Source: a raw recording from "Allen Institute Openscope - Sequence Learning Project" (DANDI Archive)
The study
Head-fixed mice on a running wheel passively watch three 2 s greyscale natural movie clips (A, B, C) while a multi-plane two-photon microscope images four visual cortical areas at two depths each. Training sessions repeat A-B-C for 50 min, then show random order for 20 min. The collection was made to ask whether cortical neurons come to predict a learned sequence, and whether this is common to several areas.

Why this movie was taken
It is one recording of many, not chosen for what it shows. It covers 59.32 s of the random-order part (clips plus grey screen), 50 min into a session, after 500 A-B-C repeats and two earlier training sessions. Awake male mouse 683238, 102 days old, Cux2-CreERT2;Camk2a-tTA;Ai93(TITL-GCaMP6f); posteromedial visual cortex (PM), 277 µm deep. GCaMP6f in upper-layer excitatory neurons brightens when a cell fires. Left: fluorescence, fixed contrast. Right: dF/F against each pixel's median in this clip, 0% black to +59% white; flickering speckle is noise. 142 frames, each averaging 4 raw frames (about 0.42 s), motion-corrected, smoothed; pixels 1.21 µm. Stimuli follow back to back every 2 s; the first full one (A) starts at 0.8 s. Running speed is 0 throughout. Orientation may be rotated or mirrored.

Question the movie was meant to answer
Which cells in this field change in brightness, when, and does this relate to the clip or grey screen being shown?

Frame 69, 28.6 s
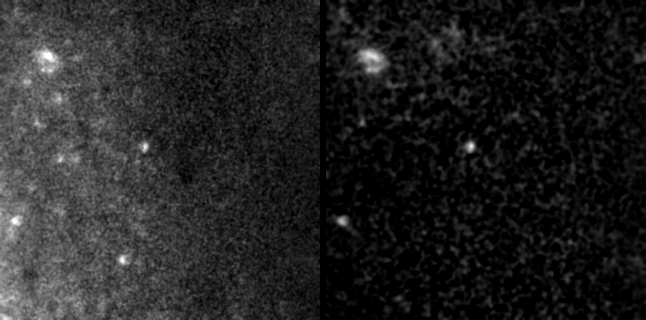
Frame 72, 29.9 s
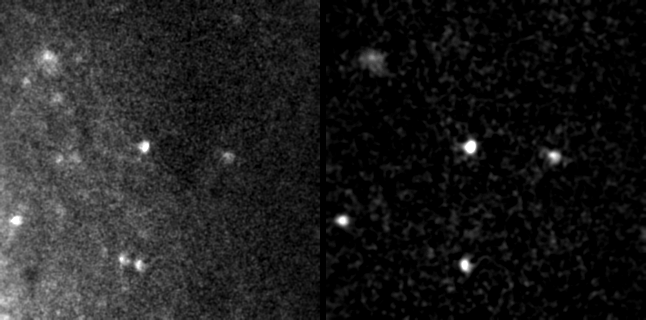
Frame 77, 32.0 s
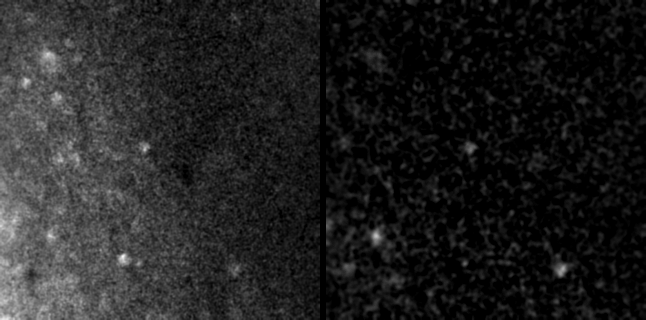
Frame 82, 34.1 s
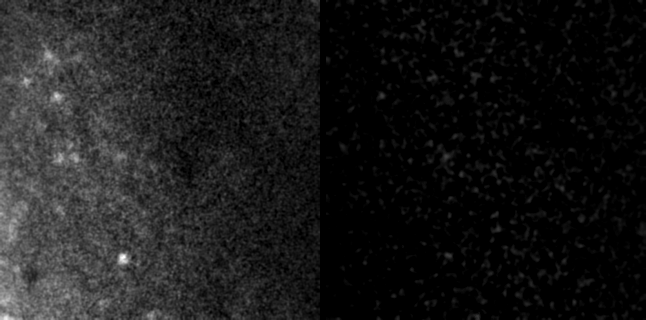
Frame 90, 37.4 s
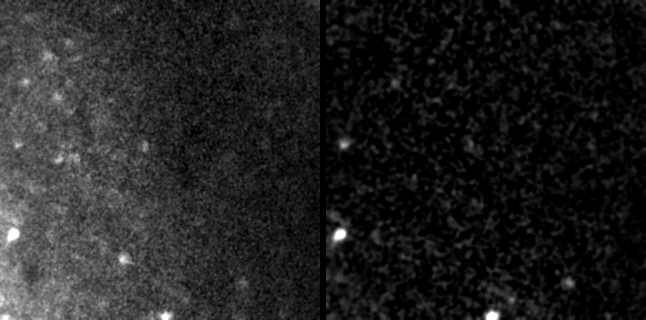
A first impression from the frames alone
A small cell fires about 0.5 s after an invisible grey-to-grey boundary in both double-grey periods. Seen: grey screen runs for two slots only twice (26.9-30.9 and 52.9-56.9 s). In both, this cell becomes strong about half a second into the second slot (29.4 s; 55.5 s). In both, the large upper cell rises just before it (28.6 s; 54.7-55.1 s). The screen does not change at that boundary, so a visual onset response cannot explain the timing. Inference: the cells could be timing from the last clip's offset or following the trained 2 s rhythm, for example a signal for a missing clip. Against this, the cell also fires at 51.3 s in C and weakly at 42.1 s in a single grey, there are only two cases, and the large cell's rise at 54.7-55.1 s coincides with a possible focal shift.

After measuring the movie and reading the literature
Visual cortex cell fires midway through grey screens
One neuron in a mouse's visual cortex lit up about 2.6 seconds into both four-second grey screens, but two of its four events fell elsewhere and similar coincidences occur by chance in about one in eight comparable stretches, so it is not shown to mark a missing film clip.

First, what cannot be run: the claim needs this cell aligned to every double grey in the 20-minute block, with pupil and face data. Only two double greys are available, and the tests that could be run did not support timing to the boundary.

The brightening is real. A small PM cell reaches 0.90 dF/F in the first four-second grey and 0.47 in the second, against noise of 0.037. Onsets are 0.55 and 0.63 s after the invisible boundary. The brighter neighbour does not change and motion is under half a pixel. Averaging four raw frames limits timing to 0.42 s but cannot create the events; nor can the median-based display, because I measured the fluorescence panel. The excerpt could create the apparent regularity: 59 s holds two cases of many.

The timing claim fails on counts. Two of four events lie outside double greys: 1.2 s into a single grey and 0.4 s into clip C. If the cell reported missing clips, the first slot of each grey should count too, yet it gives no consistent response. The cell was picked from a field of 45 active spots, two on the large cell. A match in the second slot arises somewhere in the field in about 12-18% of shuffles at one-frame tolerance, and in 12% of 108 pairs of clip-only windows. The large cell rises first both times, but its lead is 1.3 s then 0.4 s, and each fires without the other.

Some evidence goes against pure coincidence. Alone, the match is unlikely (p = 0.005 to 0.035), and two or three cells, depending on tolerance, repeat their lag somewhere in the two double greys (p = 0.012 to 0.045). The clip-C event also begins 2.43 s after the preceding grey began, so a delay after clip offset covers three of four events. That idea is post hoc, misses two of five greys and gives p = 0.11 in the field-wide scan. Inside a double grey it cannot be separated from a boundary signal.

In other movies, V1 was at chance, AM was too dim, and the same PM site was silent during A-B-C, which fits grey preference or sparse firing alike.

The nearest paper opened, PMC10849505, already shows V1 activity at an unmarked omission and structured grey activity; PMC13496207 shows elapsed-time coding without prediction. What would be new is a single PM cell near 2.5 s, which is not established. "Not real" refers to the timing phenomenon, not the brightening. The cause is untested, and nothing is claimed beyond this one cell.

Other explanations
1. Response timed from clip offset or grey onset (elapsed time or slow offset response), about 18%. For: onsets 2.43, 2.55 and 2.63 s after the start of 3 of 5 grey periods; the 51.33 s event in clip C fits this and not a grey-to-grey boundary; the any-lag excess (p = 0.012-0.045). Against: 1.17 s in a fourth grey, no detected onset after the fifth; scan over all greys p = 0.11 for the field and 0.07 for the cell alone; V1 at chance; post hoc. 2. Missing-clip signal on the learned 2 s rhythm, about 4%. For: the double-grey timing; 3 of 4 events begin 0.43-0.63 s after some slot start, but one of these starts a real clip. Against: 2 cases; the first slot of each grey is equally a missing clip and gives no consistent event; the block was random with frequent greys; no 0.5 Hz or 6 s rhythm at this site during A-B-C; no population peak at the boundary in V1. Within double greys, offset and boundary timing differ by exactly 2 s and cannot be separated. 3. Arousal, eye or face movement in quiet grey: untested and counted within the 72%; wheel speed is 0, pupil and face not available. 4. Focus, motion or bleed-through, about 3%: the neighbour is flat and motion sub-pixel; a small dip in the depth index at frame 72 remains after masking, but the event spans frames 71-75. 5. Large cell leading the small cell as a fixed sequence, about 3%: cross-correlation peak 0.31, p = 0.23, no fixed lead.

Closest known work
Nearest: PMC10849505 (opened, passages read), mouse V1 layer 2/3 two-photon imaging after passive training on ABCD gratings. Same: excitatory activity rises at an unmarked boundary when an expected element is omitted (B held on), and grey between sequences carries temporally structured activity (a group about 300 ms after grey onset, another ramping to 800 ms), largely unchanged by training. Differs: V1, gratings, sub-second intervals, many trials; only 1 of 107 B-responsive cells fired exclusively at the omission. Left as new, if real: one PM cell, 2 s natural clips, a delay near 2.5 s; not established here. PMC13496207 (opened, passages read): medial visual and parietal cortex, passive mice; interval dynamics exist in naive animals and encode elapsed time without prediction (grey intervals 0.5-2.5 s); broad ramps, not one cell at 2.6 s. PMC12094227 (opened, passages read): visual cortical firing ramps through an omitted image with no time-locked onset; active task, 250 ms images. PMC12953763 (not opened, abstract): time-locked omission responses in mouse auditory cortex. PMC11787536 (not opened, abstract): omissions in the Allen Visual Behavior data.

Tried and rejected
Focal shift at 54.7-55.1 s: not seen in depth index or motion; the large cell and neurites brighten while the compact cell is steady. Large-to-small sequence: no fixed lead, p = 0.23. Population response to the boundary: no consistent peak; in the second double grey PM onsets cluster around it (4, 3 and 2 per 0.5 s bin from 1.5 s), but not clearly in the first (2, 1, 3), and not in V1. Learned 2 s or 6 s rhythm at the same site: none, while that movie gave 120 events elsewhere. Caveat: the field registers (r = 0.87), but only 16 of 45 active spots were active in both movies, so silence on another day is common. Fixed-lag scan over all greys: p = 0.11 PM, 0.91 V1, 0.26 LM. Threshold and tolerance checks do not rescue the second-slot match (p 0.12-0.27); the any-lag match ranges from p = 0.001 to 0.3, and the 0.001 counts the large cell twice; merged it is 0.012-0.028.

